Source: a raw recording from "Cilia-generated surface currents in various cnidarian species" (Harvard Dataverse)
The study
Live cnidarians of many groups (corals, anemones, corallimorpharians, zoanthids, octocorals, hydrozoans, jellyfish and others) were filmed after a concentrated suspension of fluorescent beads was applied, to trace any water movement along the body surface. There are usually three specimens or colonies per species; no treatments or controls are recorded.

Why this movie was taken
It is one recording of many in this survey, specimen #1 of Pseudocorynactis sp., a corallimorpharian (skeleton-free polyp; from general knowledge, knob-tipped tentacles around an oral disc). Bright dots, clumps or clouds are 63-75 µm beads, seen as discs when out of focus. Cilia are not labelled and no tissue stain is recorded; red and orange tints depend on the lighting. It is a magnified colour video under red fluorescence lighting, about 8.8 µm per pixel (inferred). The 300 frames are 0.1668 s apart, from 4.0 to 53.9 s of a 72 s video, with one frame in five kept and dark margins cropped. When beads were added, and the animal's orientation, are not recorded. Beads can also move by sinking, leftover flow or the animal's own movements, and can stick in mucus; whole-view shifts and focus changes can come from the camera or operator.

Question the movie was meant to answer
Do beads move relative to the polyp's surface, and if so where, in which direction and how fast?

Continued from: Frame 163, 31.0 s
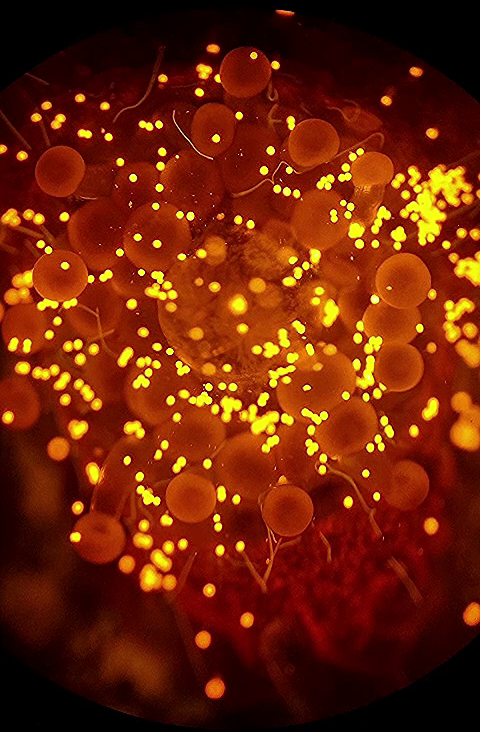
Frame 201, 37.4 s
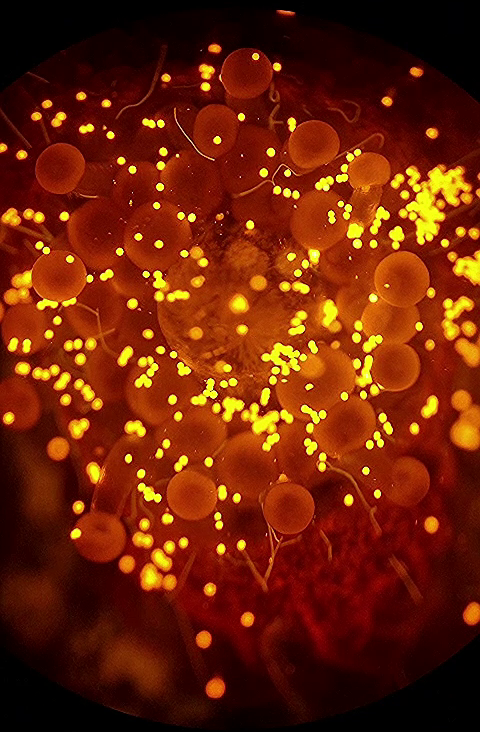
The polyp's disc margin still circulates beads even though the disc centre is quiet. The clump that surged inward stays near the centre for over six seconds, and several blurred beads around it also stop, probably settled on tissue outside the focal plane. No swallowing is visible.

At the far rim, one of two paired beads waits, then sweeps onto the disc at up to about 0.5 mm/s along the route the clump took, but it does not settle: it turns about 0.4-0.5 mm from the centre and drifts back outward. On the dense-cluster side, beads in the eddy toward the far tentacles keep circling at about 0.08-0.09 mm/s. In the eddy toward the column, many beads now crowd into a knot that keeps rearranging, so it is held at least partly by recirculating water as well as any mucus.

On one acrosphere opposite the dense cluster, a bead that had long sat near the top creeps disc-ward across the surface at about 0.013 mm/s. It could be rolling off the dome or moved by cilia.

A broad blur above the far disc still drifts toward the dense cluster at about 0.05 mm/s, widening as it probably leaves the focal plane. The acrospheres keep their arrangement, so contraction does not explain these movements.

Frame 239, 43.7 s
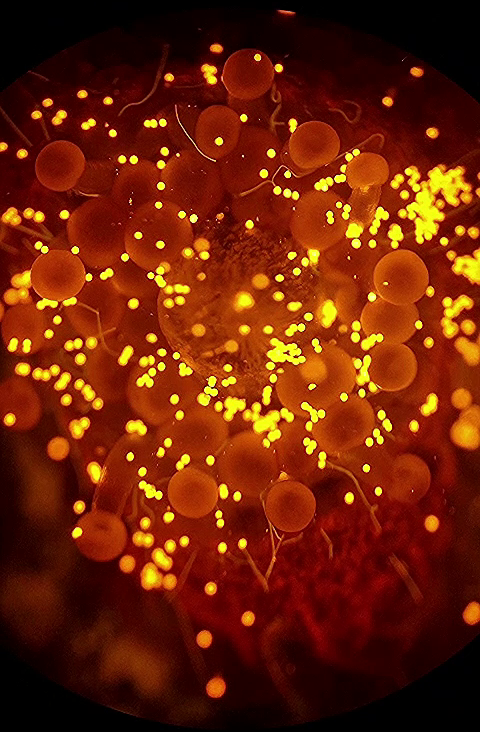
The polyp's disc margin still drives beads round in place instead of feeding the mouth. On the dense-cluster side toward the far tentacles, several beads follow one another in from the rim at about 0.09 mm/s, blur as they near the disc centre, turn, and come back to the rim at about 0.06 mm/s. Their blur changes around the loop, so the path probably tilts out of the focal plane, inward along the tissue and outward off it. The neighbouring eddy toward the column moves more slowly, about 0.05 mm/s, around its knot of trapped beads.

From the column side, one blurred bead creeps about 0.25 mm inward over the six seconds, at a fairly even 0.04 mm/s. The clump and its neighbours near the disc centre drift only about 0.01 mm/s, away from the column and toward the dense cluster, and none visibly disappears, so ingestion is still not shown. The bead crossing an acrosphere reaches its disc-ward rim and stops there.

The broad blur over the far disc fades by about 39.5 s, exposing mottled tissue, so the upper water there has probably lost its tracer. The eddies outlast that visible upper stream, which favours a source at the tissue, probably cilia. The acrospheres keep their arrangement, so no contraction is evident.

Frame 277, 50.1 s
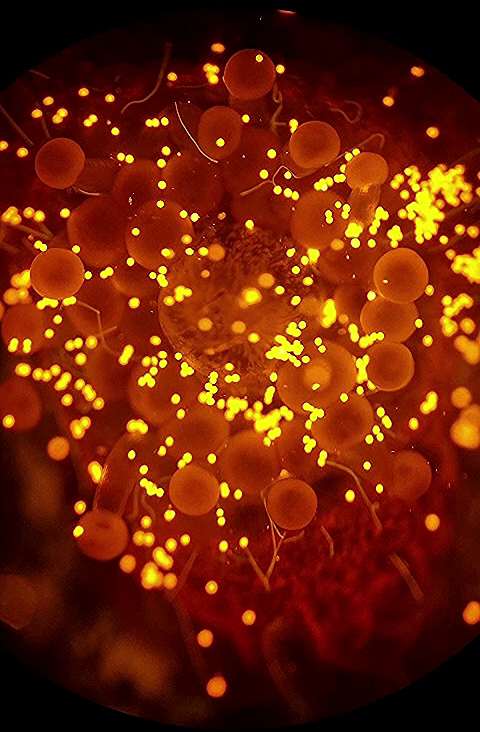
The eddy at the polyp's disc margin toward the far tentacles is still turning after 46 s, while the rest of the disc has slowed to a creep. Beads in it travel 0.3-0.6 mm along curved paths in these six seconds, at about 0.06-0.07 mm/s in both directions, yet most end within 0.1 mm of where they began. The neighbouring eddy toward the column is slower, near 0.04-0.05 mm/s, and more of its beads sit locked in the knot.

At the centre, the clump and two blurred neighbours shift together by about 0.06-0.08 mm (about 0.01 mm/s), away from the column and toward the dense-cluster flank. Their shared motion could be weak water drift, or disc tissue slowly flexing beneath settled beads. One bead from the column side continues inward at about 0.03 mm/s, while a close neighbour moves partly the opposite way at about 0.02 mm/s; a blurred bead near the far rim also creeps onto the disc at about 0.03 mm/s.

Such local, long-lived circulation suits continuous driving at the tissue better than leftover stirring, but the slowing is real and unexplained: beads clumping together, weaker ciliary beating, or fading outside flow could each contribute. The clump stays visible, so ingestion is still not shown.

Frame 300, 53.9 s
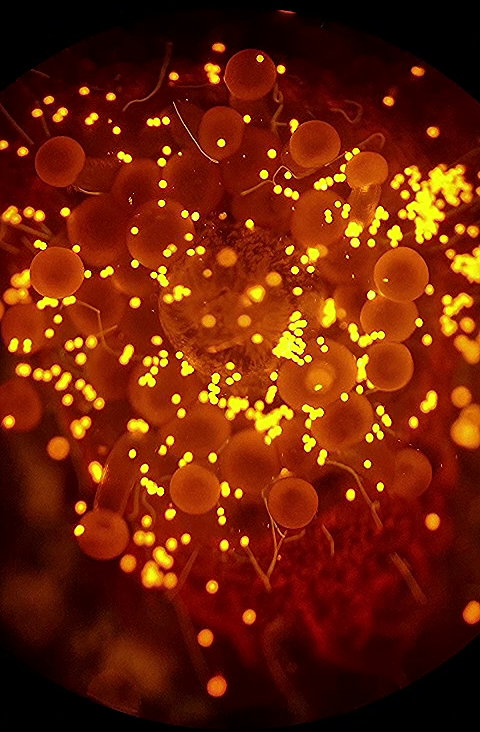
Beads at the polyp's disc margin are on the outward limb of the slowing eddies, and several end in the knot at the rim. In the eddy toward the far tentacles, beads return rimward at about 0.03-0.05 mm/s, slower than before. At least two beads reach the knot lying between the column side and the dense cluster, which tightens as it gains them. Over the central disc several blurred beads, the clump included, still shift together toward the dense-cluster flank at about 0.01-0.03 mm/s.

The acrospheres and disc margin barely shift, so local water drift now seems likelier than tissue flexing, although slow movement of the inner disc cannot be excluded. Tiny specks between the tentacles, where any can still be followed, continue mostly inward at about 0.05 mm/s, so the inflow toward the disc has not reversed. Beads meeting at one rim site therefore fit trapping where inflow turns back, with mucus perhaps binding them once they touch.

The movie thus shows clear transport relative to the polyp: inward across the tentacle crown, then round in small loops at the disc edge. Cilia are the likeliest driver, but nothing here isolates them. The clump remains visible, so no ingestion is shown.

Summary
The polyp spreads its acrospheres, probably armed with stinging and sticking capsules, around an oral disc. They largely keep their arrangement throughout, so contraction does not explain the bead traffic. From the start, beads and finer specks between the tentacles converge on the disc, mostly at about 0.05 mm/s, while blurred beads higher in the water slide sideways toward the dense cluster at 0.05-0.2 mm/s. At the far rim the inflow speeds up, to 0.4-0.5 mm/s in single beads and in the four-bead clump that crosses about 0.6 mm to near the disc centre at 26.5-28.5 s. Most incoming beads do not reach the centre: they turn back about 0.4 mm short of it, in small eddies at the disc margin. Two of these, on the dense-cluster side, are distinct from about 17 s and keep circling beads to the end, slowing from about 0.09 to 0.04 mm/s. One gathers the knot. The upper stream loses its tracer after about 30-40 s. No swallowing was seen.

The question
Largely answered for motion. Beads clearly move relative to the polyp: inward over the tentacle crown, with inward tracks several times commoner than outward ones for most of the movie and aimed at the disc centre; then in loops 0.2-0.5 mm across at the disc margin, inward at about 0.1 mm/s in sharper beads and outward at about 0.07 mm/s in blurrier ones, a circuit taking roughly 7-11 s. Compare 17.0-19.2 and 39.5-45.2 s. Beads also circle between the disc and the tentacle bases in another specimen of this survey. Stirring on so small a scale should die within a second or so, which makes cilia the likeliest driver, and cilia make similar vortices in a reef coral that vanish when beating is arrested (PMC7200650). The movie has no such control, so dish-scale circulation, slope and mucus remain possible contributors. No steady stream into the mouth is shown.

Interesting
1. The disc margin traps beads in eddies and does not feed them to the mouth; one eddy packs them into a knot by 53.9 s. This may hold food where it can be tasted and bound in mucus, or simply stir the boundary layer. The trapping is clear; its use is a guess. Stain mucus, add food-coated beads, and compare live with cilia-arrested polyps.

2. Many settled beads lie between acrospheres, with few on them, and one bead creeps disc-ward across an acrosphere at about 0.013 mm/s until it reaches the edge at about 42 s. Beads may roll off the domes, or the surface may move inert particles off. The creep is clear; the cause is not. Film in side view, with tilted polyps.

3. The clump waited at the far rim for about 15 s, then surged as fast as single beads do on that path. This suggests adhesion, then release into a standing stream that is fastest at the disc edge. The shared speed is measured; the adhesion is inferred. Use neutrally buoyant beads, imaging depth and ciliary beating after stirring has died away.

